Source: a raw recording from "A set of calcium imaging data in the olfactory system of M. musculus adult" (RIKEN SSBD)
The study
In vivo two-photon GCaMP imaging of the adult mouse olfactory system (sensory neuron cell bodies, their axon terminals in glomeruli, and mitral/tufted cells), comparing activity during nasal airflow (natural breathing, artificial sniffing or continuous flow) and during odors at several dilutions.

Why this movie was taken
It is one odor trial of many, in a tracheotomized mouse with GCaMP3 in mitral/tufted cells (dendrites in glomeruli, inferred). Odor: ethyl hexanoate 1:100 (dilution inferred from the file name). Artificial sniffing, one cycle per 0.6 s (inferred). Stimulus times are not recorded; onset at about 55 s is inferred from other sampled trials, offset unknown. Both panels show the same 509 x 509 µm field, 1.99 µm per pixel. Left: fluorescence in gray, fixed contrast, gamma 0.8, lightly smoothed. Right: dF/F against the mean of 48-53 s, 4 µm blur: black no change, red +30%, yellow +80%, white +150% or more, blue -25%, cyan -50%. 88 frames, 0.429 s apart, 3-frame running mean, 39.9 to 77.3 s of an 81 s recording. No motion or bleaching correction; detector offset not subtracted. Sniffs are not resolved; fast flicker or banding may be aliasing.

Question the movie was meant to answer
Does fluorescence change around the inferred odor time, and if so where, in which direction and for how long?

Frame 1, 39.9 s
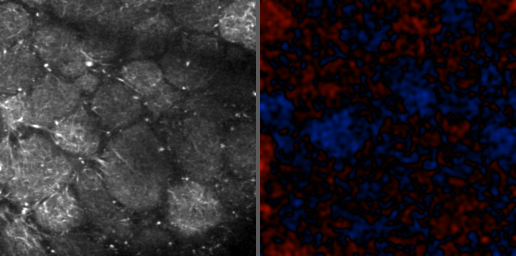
These are glomeruli of the olfactory bulb, rounded knots of neuropil roughly 80-170 µm across where smell first meets the brain. From other work, each glomerulus collects axons from sensory neurons sharing one odorant receptor. Those axons release glutamate onto the tufted dendrites of mitral and tufted cells, and local interneurons restrain both sides. GCaMP3, inferred to be in the mitral/tufted cells, brightens as calcium enters these dendrites, so it reports bulb output neurons after inhibition has acted. The fine filaments filling several glomeruli fit dendritic tufts, and the brighter strands between them are probably dendrites passing to or between glomeruli.

The tracheotomy separates breathing from nasal airflow, so the pump sets the sniff. Airflow alone can drive many sensory neurons mechanically, and the experiment asks how ethyl hexanoate alters that ongoing activity.

About 15 s before the inferred odor onset, the network is near its resting level. Most of the field shows only noise-like change, but a filament-rich glomerulus left of center and a few others sit modestly below their 48-53 s reference. Because these dips follow glomerular outlines, they probably reflect slow differences in spontaneous or airflow-driven activity, though slight drift in focus could contribute.

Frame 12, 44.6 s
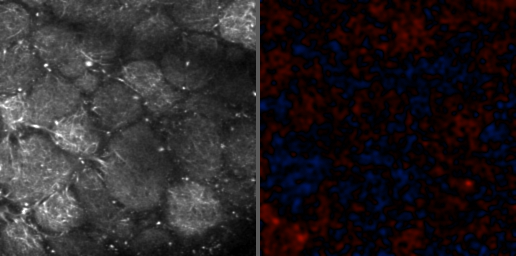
The mitral/tufted network is still idling before the inferred odor, with weak activity that waxes and wanes without a lasting change. The filament-rich glomerulus left of center loses its dip within about a second, dips faintly again near 42.9 s and recovers. That corrects my earlier reading of "slow differences": these are brief fluctuations. The large glomerulus at lower left and its neighbours rise slightly together around 40.8, 42.5 and 43.8 s, falling back between; by 44.6 s the large one is just below reference.

Neighbouring glomeruli rising together suggests a shared drive, probably airflow. The roughly 1.5 s spacing is about what 0.6 s sniffs would produce when sampled every 0.43 s, so the apparent rhythm may be aliased sniff activity; small brain movements could also contribute. The dendritic tufts keep their resting appearance, so this flicker, well under 30% for most glomeruli, is the background an odor response must exceed.

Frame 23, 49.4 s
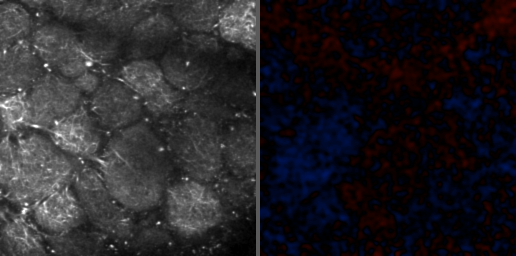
The mitral/tufted network is still at its resting level, and what fluctuates is largely individual glomeruli. The glomerulus in the upper-left corner rises at about 46.3-46.8 s and then settles. The dim neuropil between the large lower-left and large central glomeruli rises around 46.8-47.6 s, while the large lower-left glomerulus and its filament-rich neighbour sit below reference. By 48.5 s the lower-left group is slightly raised together, and by 49.4 s much of it has dipped.

The opposite signs at 47.6 s weaken my idea that one shared drive explains the flicker. Glomeruli probably receive different airflow or spontaneous input, or respond at different sniff phases that slow sampling turns into apparent opposition. From other work, sister mitral/tufted cells share receptor input and are electrically coupled in their tufts, which could explain why a glomerulus often changes as a unit. Nothing lasts or clearly exceeds the earlier flicker.

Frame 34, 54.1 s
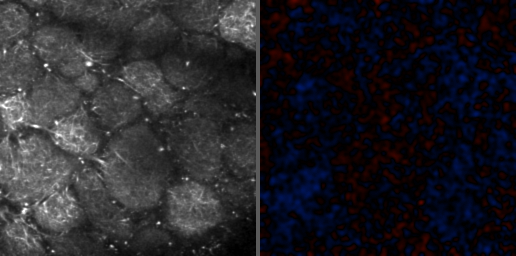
The mitral/tufted network stays at its airflow-driven or spontaneous baseline up to about 1 s before the inferred odor onset, with no sign of an early response. Single glomeruli still rise or dip briefly as units. The dim glomerulus between the large lower-left and large central ones goes from slightly raised to below reference between 49.4 and 50.2 s, then recovers. The one just above the large central glomerulus rises at 52.4 s, and the filamentous one to its right dips at 53.2 s; neither change lasts. By 54.1 s part of the large lower-left glomerulus is again slightly low.

These dips probably mean the dendrites hold some ongoing calcium signal that can fall, which matters because odor could suppress glomeruli as well as excite them. Aliased sniffing or slight movement remains possible. Changes through 53 s lie within the reference window, so they must average to near zero there. At 53.2 and 54.1 s, just outside it, the network shows no consistent shift.

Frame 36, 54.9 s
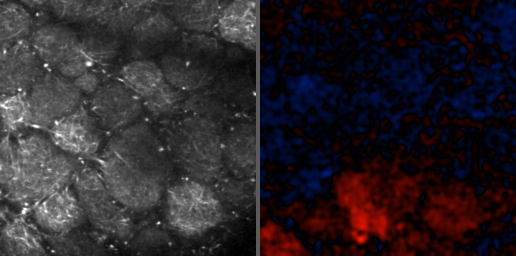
The mitral/tufted dendrites of several lower glomeruli have begun to take up calcium together, probably the start of the ethyl hexanoate response. Nothing exceeds the earlier flicker at 54.5 s. By 54.9 s, the small filamentous glomerulus and the dim one below it, between the large lower-left and large central glomeruli, average about 15-20%, brighter in places. The filament-rich lower-right glomerulus, the bottom-left corner and the lower part of the large central glomerulus rise less. Receptor axons tuned to the ester are probably releasing glutamate there, while the large lower-left glomerulus stays near or slightly below reference.

The extent may mislead: the rise fades across the large central glomerulus instead of stopping at its border. If lines are scanned downward, lower tissue is sampled later, so the quiet upper glomeruli may simply not have been caught yet. The three-frame average also places onset slightly early. Faint dips above match earlier flicker, so I would not call them suppression.

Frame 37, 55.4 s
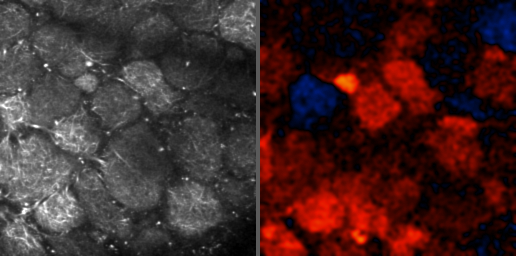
Ethyl hexanoate is now probably driving mitral/tufted dendrites in many glomeruli across the field, while a few lose calcium. A very small upper glomerulus rises most, to roughly 45%. Its larger neighbour, the filamentous pair beyond that and one right of the large central glomerulus gain about 15-25%. The filament-rich glomerulus below the large lower-left one has joined at a similar level, but the filament-rich lower-right glomerulus has fallen back toward baseline. The upper glomeruli joining one frame later fits downward scanning, so the earlier lower-field pattern was probably not where the response truly began.

The dim glomerulus beside the brightest responder and the one in the upper-right corner fall by only about 5-10%, but with edges matching their outlines. Local interneurons recruited by excited glomeruli may be inhibiting them, or their receptor neurons may be releasing less glutamate. The dips are more sharply confined than the faint ones at 54.9 s, but only persistence would separate suppression from earlier flicker.

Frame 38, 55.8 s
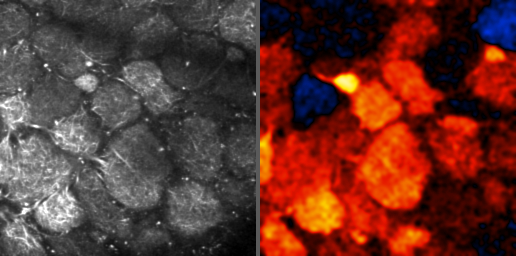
Ethyl hexanoate now drives mitral/tufted dendrites well above the earlier flicker. The very small upper glomerulus reaches about 100%, its larger neighbour about 50%, and the filament-rich one below the large lower-left glomerulus about 60%. Calcium also rises along a thin strand from the smallest responder, probably a dendrite leaving its tuft.

The large central glomerulus is a late recruit, jumping from near baseline to about 40% almost throughout its outline, though more on its left than its right. Glomeruli above and below it rose earlier, so scan order alone cannot explain the delay. Its receptor neurons probably respond more slowly or needed another sniff. Because three frames are averaged, its true rise is probably steeper and larger.

The upper-right corner deepens to about -15% against these rises, while the dip beside the smallest responder stays at only about 7%; the filament-rich lower-right glomerulus stays near baseline. Selective suppression becomes more plausible in the corner, but consecutive averages share data, so this is weak proof of persistence.

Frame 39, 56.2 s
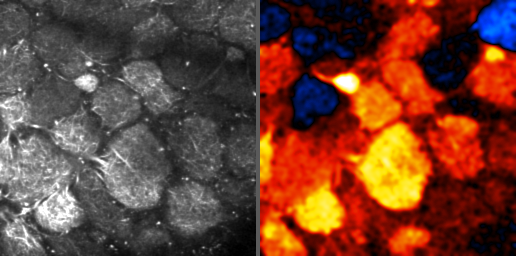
Ethyl hexanoate is now both exciting and suppressing mitral/tufted dendrites, and the strongest examples of each are growing together. The late-recruited large central glomerulus doubles its rise to about 75%, overtaking its upper neighbour, which gains little beyond 55%. Receptor input is probably still building in one and levelling off in the other. Calcium also climbs in the strands entering the central glomerulus from the left, probably dendrites feeding its tuft. The smallest responder nears 140%, and the filament-rich one below the large lower-left glomerulus reaches about 85%.

The upper-right corner glomerulus deepens to about -25% while the tiny glomerulus touching it rises to about 70%. Such a sharp opposite-sign border, with structures staying in place, favours real suppression over drift. The dip beside the brightest responder holds at only about 7-9%, and fainter ones take shape in the upper-left glomeruli. Lateral inhibition or weaker airflow-driven receptor input could explain them. This signal cannot separate the two, but in other work suppressed mitral/tufted calcium was nearly always matched by reduced glutamate input (PMC8059884), which favours weaker input.

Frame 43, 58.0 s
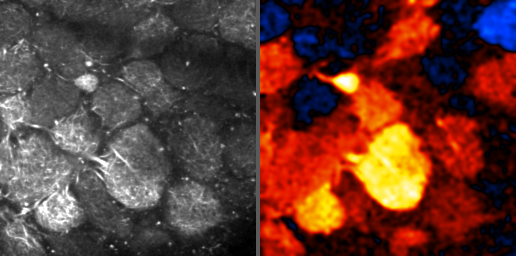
The mitral/tufted response to ethyl hexanoate is separating into brief and sustained components. The large central glomerulus reaches about 90% by 56.7 s and stays near 80-90%, which suggests that odor is still arriving, while many others are already losing calcium. The tiny glomerulus beside the upper-right corner collapses from about 70% to 33% between 56.7 and 57.1 s and is near baseline by 58.0 s; its burst lasted about 1.5 s, or two to three sniffs. The filamentous pair fades steadily from about 40% almost to baseline, and the smallest responder slips to roughly 130%. Receptor adaptation or inhibition of receptor terminals and tufts could shorten these responses, each to a different degree.

The upper-right corner holds at about -20 to -25%, now long enough to exceed the earlier flicker clearly. The dip beside the smallest responder eases to about 5%, within earlier flicker, so it remains doubtful. The dim glomerulus right of the filamentous pair lies within about 2% of reference and cannot be called suppressed. Clear suppression is therefore rarer than excitation, and it has stopped deepening.

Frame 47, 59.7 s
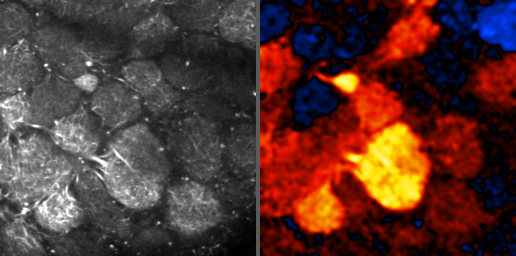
The mitral/tufted network holds the same odor map while both excitation and suppression slowly sag, probably because ethyl hexanoate is still arriving but driving less change in glutamate release. The large central glomerulus eases from about 85% to 75%, the smallest responder from about 130% to 100%, and the filament-rich one below the large lower-left one from about 70% to 55%. From other work, GCaMP3 integrates activity across successive sniffs in bulb glomeruli (PMC4429559), so these gentle declines suggest continuing input with receptor adaptation or growing inhibition. Weaker responders drop out sooner: the small glomerulus below the central one goes from about 30% to 13%.

The upper-right corner eases too, from just over -20% to just under it. A shared decline of odor-driven excitation and suppression fits both inhibition that follows its excitatory source and receptor neurons adapting to the ester. The dip beside the smallest responder shallows, then deepens again by 59.7 s, staying within about 6%, and the dim glomerulus right of the filamentous pair is near baseline; neither is clearly suppressed.

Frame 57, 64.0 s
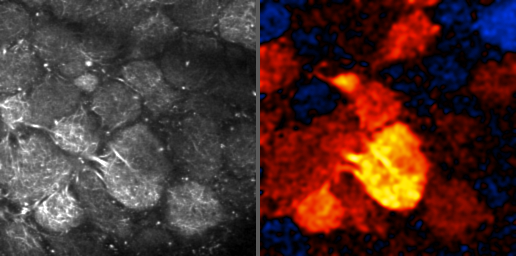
Ethyl hexanoate is probably still reaching the receptor neurons, because the large central glomerulus still fluctuates around 55-70%, but the mitral/tufted response is narrowing around it. The smallest responder falls from about 100% to 60%, and the filament-rich glomerulus below the large lower-left one eases to about 45%. Weaker glomeruli fade gradually: the one right of the central glomerulus slides from nearly 20% to 6%, while the large lower-left one wavers between about 15 and 20%. Loss of weak receptor drive through adaptation could explain this; the wavering may be aliased sniffing.

Within the central glomerulus, the right-hand part stays at about two-thirds of the left, as it has since the response built up, so its mitral/tufted dendrites were unequally driven from the start. The strands entering from the left behave differently, holding near 80-90% while the tuft declines. Those thick dendrites may keep a steadier calcium load, or clear it more slowly.

The upper-right corner has eased to about -15%, so suppression weakens alongside excitation. The bottom-left corner dips by only about 3-4% from 63 s, too recent and shallow to call suppression.

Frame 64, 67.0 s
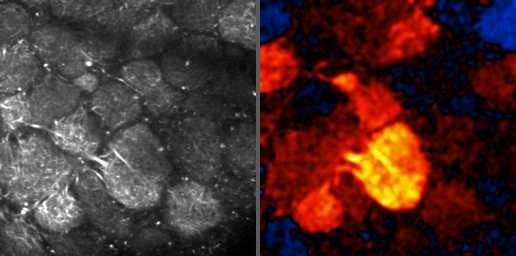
The mitral/tufted network is still in the sustained phase of its ethyl hexanoate response, about 12 s after the inferred onset, with no collapse that would suggest the odor has ended. The large central glomerulus slips only slightly, to about 55-60%, and its tuft strands on the left stay near 80%. The smallest responder eases from about 60% to 45%, and the filament-rich glomerulus below the large lower-left one to about 37%. Decay this slow fits continuing input with gradual adaptation rather than calcium clearing after input stops.

Two sites run against the trend. The glomerulus at the upper-left edge regains calcium, from about 18% to 28%, close to its level early in the response. The dim upper glomeruli left of the excited top one, unresponsive until now, begin a slow climb to about 8%. Their receptor input may be building, or their inhibition may be lifting, so the decline elsewhere is probably not one uniform bulb-wide effect.

The upper-right corner wavers between about -10 and -15%. The bottom-left dip has now lasted about 4 s, but at 3-6% it is shallow enough for drift. The dip beside the smallest responder merely fluctuates near zero.

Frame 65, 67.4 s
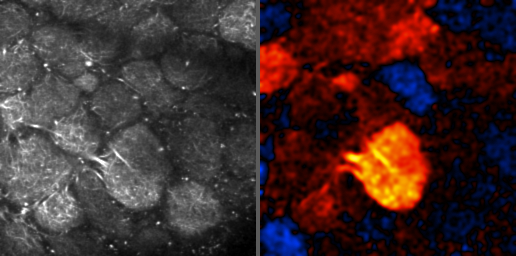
The odor drive to the mitral/tufted cells appears to be ending: excitation and suppression both loosen within one frame, which gradual adaptation would not readily produce. The filament-rich glomerulus below the large lower-left one falls from about 37% to 15%, the one above the central glomerulus from nearly 30% to about 10%, and the smallest responder to about 30%. The upper-right corner, held low for some 11 s, recovers from about -15% to -5%, and the glomerulus beside the smallest responder moves from near baseline to about 7% above it. Loss of ester-driven receptor input would also release the inhibition it recruited.

Not every glomerulus relaxes toward baseline. The filamentous pair drops abruptly to about -10%, perhaps inhibition left unopposed or a rebound at odor offset, and the bottom-left corner deepens to about -15%. The dim upper glomeruli continue their climb to about 13%. The large central glomerulus slips only to about 50%, and the upper-left-edge one holds near 27%; lingering odor or slow calcium clearance could sustain them. With overlapping three-frame averages, this is only a provisional offset.

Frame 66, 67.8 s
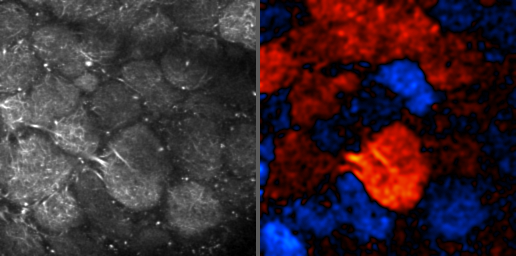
Ethyl hexanoate input has probably ended, and the large central glomerulus is now losing calcium as well. It falls from about 50% to 27% in a single frame, its steepest drop so far, which fits calcium clearing after glutamate release stops. That weakens my suggestion that lingering odor was sustaining it. It dims across its whole outline, while the tuft strands entering from the left stay highest, near 50%, perhaps because those thick dendrites held more calcium or clear it more slowly.

The relaxation overshoots in the lower field. The filament-rich glomerulus below the large lower-left one goes from about 15% to -6%, the small filamentous one beside the central glomerulus and the lower-right one also dip about 10%, and the bottom-left corner and filamentous pair reach about -20 to -25%. Upper glomeruli instead reach about 10-20%. Outlasting inhibition or depressed input could explain the lower dips. The central part of the upper rise began before the offset and was not held down by odor, so a simple rebound explains it poorly. A sniff aliased by downward scanning could also contribute, so no cause is yet established.

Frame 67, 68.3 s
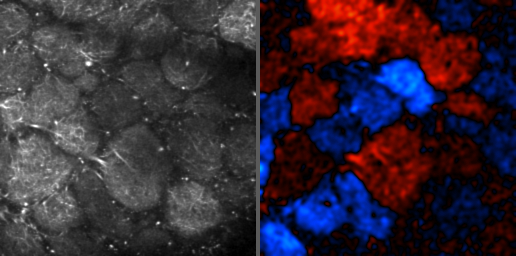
The large central glomerulus keeps clearing calcium, strengthening the case that ethyl hexanoate input has ended. Its rise more than halves again, from about 27% to 12% in one frame, about what GCaMP3 would show after glutamate release stops. The tuft strands entering from the left still lag at about 25%.

Meanwhile other mitral/tufted dendrites fall below their pre-odor level. The filamentous pair deepens to nearly -30%, the filament-rich glomerulus below the large lower-left one to about -17%, and the one above the central glomerulus to about -15%. All had been excited, so outlasting inhibition or depressed receptor input could leave them below resting drive.

The round glomerulus just above and right of the filamentous pair instead climbs to about 14%, while the top of the field reaches about 25%. Because opposite signs share the same scan lines, scan timing alone cannot explain the split. Neither riser was measurably suppressed by the odor, so post-inhibitory rebound is a weak guess; an odor-off response or renewed airflow drive fits as well. The upper-right corner returns close to baseline, and the lower-right dip shallows.

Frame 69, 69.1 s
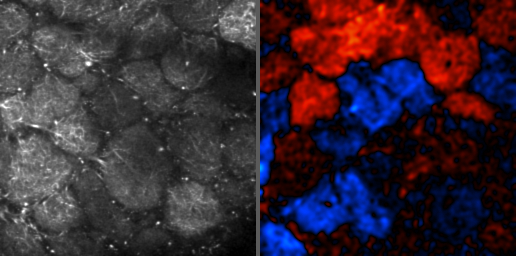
Mitral/tufted cells have finished their excitatory response in the large central glomerulus but have not settled elsewhere. Its rise falls from about 12% to near baseline by 68.7 s and stays close, with the left part slightly below reference by 69.1 s. The tuft strands that lagged have caught up, so slower calcium clearance explains them better than any lasting input.

A second, post-odor pattern is strengthening. The upper glomeruli climb from about 25% to over 30%, and the mid-left one above the filament-rich glomerulus left of center goes from about 12% to 20%. The upper-right corner, the most clearly suppressed glomerulus during the odor, now overshoots to about 10%. Rebound from inhibition or recovered airflow drive suits that corner, but glomeruli that were barely suppressed probably have another cause. Odor-offset responses occur in a few percent of bulb glomerular regions in other work (PMC3578271).

Below-baseline calcium is also redistributing: the filamentous pair eases from about -30% to -17%, while the glomerulus above the central one holds near -16% and the lower-field dips persist. Recovery is therefore set glomerulus by glomerulus.

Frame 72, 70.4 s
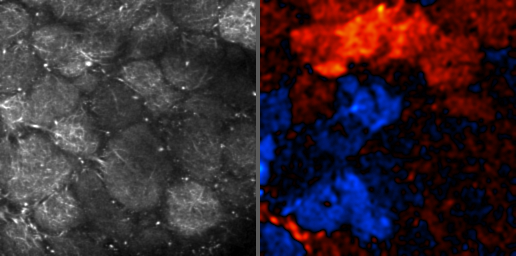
Most mitral/tufted tufts are returning to resting calcium, but a smaller set stays displaced in each direction. The filamentous pair recovers from about -17% to baseline, mostly between 69.6 and 70.4 s, as the mid-left glomerulus falls from about 20% to 7%. The round glomerulus right of the pair also eases slightly, and the shallow right-edge and lower-right dips nearly vanish. Relaxation from both sides suggests that transient after-effects of the odor are fading as ordinary airflow drive returns.

The upper glomeruli instead edge up to nearly 40%, while the one above the central glomerulus and the filament-rich one with its dim neighbour in the lower field stay near -15%. Such persistence makes sniff aliasing a poor explanation. Slow inhibition or receptor depression could maintain the dips, and altered airflow drive the rise. A narrow rise bordering the bottom-left corner follows bright strands. The tissue has shifted sideways by well under 1 µm, too little to create it, so it is probably calcium in dendrites there.

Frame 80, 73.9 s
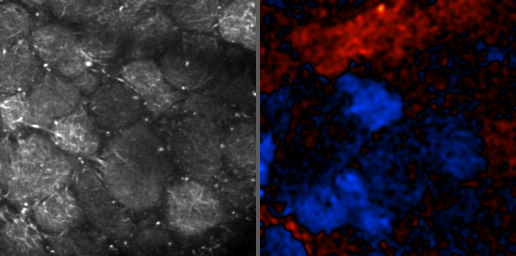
The mitral/tufted network is losing its post-odor excess faster than its post-odor deficit, so the two probably have separate causes. The upper glomeruli hold near 35-40% until 70.9 s, then fall to roughly 20%. The round glomerulus right of the filamentous pair loses over half of its peak rise by 71.7 s and is near baseline by about 73.4 s, as would be expected if an odor-off response or enhanced airflow drive is subsiding.

The glomerulus above the central one instead stays near -17% and becomes more uniformly low, filling its own outline while its neighbours lie near baseline. The lower-field pair eases only slightly. Dips lasting over 5 s after odor outlive GCaMP3 decay, so these tufts probably still receive less drive or more inhibition than before.

The glomerulus right of the central one newly slips about 7% by 71.7 s and holds there. Excited earlier but near baseline since about 63 s, it makes a late dip that immediate odor offset explains poorly. A similar late dip recurs in two repeats of this odor, so a slow after-effect is more likely than a chance fluctuation.

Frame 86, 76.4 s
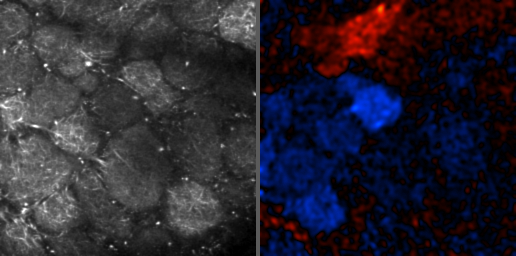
Recovery of the mitral/tufted tufts is now local, with some glomeruli regaining resting calcium while others stay displaced about 9 s after the probable odor offset. In the lower field, the small filamentous glomerulus beside the central one and its dim lower neighbour climb from about -15% to baseline. The filament-rich one next to them recovers little, staying near -12%. The glomerulus right of the central one also remains 5-9% low, which fits a slow after-effect better than flicker.

The glomerulus above the central one stays near -17%, with no sign of recovery. Slow receptor depression or lasting inhibition confined to that glomerulus could explain it better than a bulb-wide effect.

The upper rise narrows and its core levels off near 20%, so excess is no longer fading faster than deficit. Shallow dips in the large lower-left glomerulus and its neighbours remain close to flicker. Sideways drift is far too small to explain these late offsets, and the fine dendritic texture stays in place, so a focus change is also unlikely to account for the larger ones.

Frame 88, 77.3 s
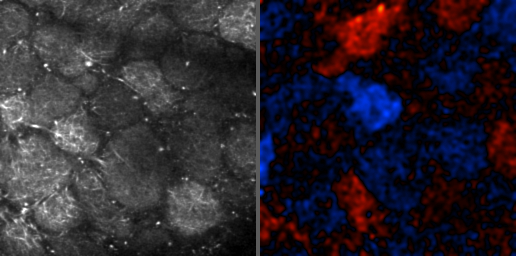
The mitral/tufted network ends the movie with resting-like fluctuation back in most glomeruli, while a few after-effects persist about 10 s after the probable odor offset. In the lower field, the filament-rich glomerulus below the large lower-left one recovers from about -12% to -3%, and the large one reaches baseline. The small filamentous glomerulus and its dim neighbour overshoot to about 10%. The right-edge glomerulus rises similarly, while the upper-right corner dips about 8% beside a rising neighbour. These new, mixed-sign shifts are close to pre-odor flicker, so they probably reflect returning airflow-driven or spontaneous activity, not a new odor response.

The glomerulus above the central one stays near -16% and the upper core near 20%, with sharp borders between them. Lasting inhibition or receptor depression in the former, and altered airflow drive in the latter, remain plausible. Both offsets also end two repeats of this odor, and each repeat starts near the same resting fluorescence, so they look like repeatable after-effects that reverse between trials and not accumulating drift. When they reverse is beyond the movie.

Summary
Each olfactory bulb glomerulus pools axons from sensory neurons that, from other work, share one receptor. GCaMP3, inferred to be in mitral/tufted dendrites, reports the calcium left after excitation and local inhibition combine. Until 54.5 s these tufts only fluctuated, probably with airflow or spontaneous input.

Calcium rose in several glomeruli from 54.9 s. The smallest responder rose most, to about 140% by 56.2 s. The large central glomerulus joined at 55.8 s and reached about 90% by 56.7 s. A few lost calcium, most clearly the upper-right corner at about -25%. Weaker responses faded within seconds, while the central glomerulus held nearly 60% at 67.0 s. Suppression eased too, to about -13%.

From 67.4 s excitation and suppression both loosened, probably because odor input ended, and the central glomerulus was near baseline by 68.7 s. Some previously excited tufts then fell below rest while upper glomeruli, already creeping up from about 65 s, rose to nearly 40%. Most had returned to resting-like fluctuation by 77.3 s, but not all.

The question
Yes: fluorescence changes around the inferred odor time, in both directions and glomerulus by glomerulus. Increases begin at 54.9-55.4 s; the briefest lasts about 1.5 s, but the central one lasts about 13 s (55.4, 64.0 and 68.3 s frames). The upper-right corner stays low for about 12 s, weakening as it goes (56.2 and 64.0 s). After-effects of both signs follow (68.3 s), and a few remain at 77.3 s.

The movie answers where and in which direction clearly for the strong changes, and how long only partly. Two repeats of the same odor show the same onset, offset and main after-effects, and the tissue shifts sideways by well under 1 µm, so these are not chance or lateral drift. Odor offset is still inferred from the response itself, the last after-effects outlive the recording, and weak shifts remain close to flicker. Without a blank trial, odor specificity is unproven.

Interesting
1. Several responses reversed after the probable offset. The filamentous pair went from about 40% to nearly -30%, while the suppressed upper-right corner overshot to about 10%. This could be outlasting inhibition and rebound, or changed receptor input; in other work mitral/tufted suppression mostly follows reduced glutamate (PMC8059884). The upper and round glomeruli also rose without clear earlier suppression, so rebound does not explain everything. I am sure of the pattern, which repeats, less of the cause. Timed odor, glutamate imaging and local inhibitory blockade would test it.

2. The central glomerulus joined about one frame late, yet outlasted early responders, and its entering strands barely declined until the offset. Its receptor neurons may respond slowly and adapt little. The delay recurs in the repeats, though frame averaging blurs it. Imaging receptor terminals and tufts together, faster and locked to sniffs, would show where it arises.

3. The glomerulus above the central one, excited by odor, stayed near -16% from about 69 s to the end, in the repeats too, yet repeats begin near its resting level. Receptor depression or lasting inhibition could explain it. I am fairly sure it is neural because it is sharply outlined and repeatable. Longer recordings with a calcium-insensitive reference and odor-free trials would test this.

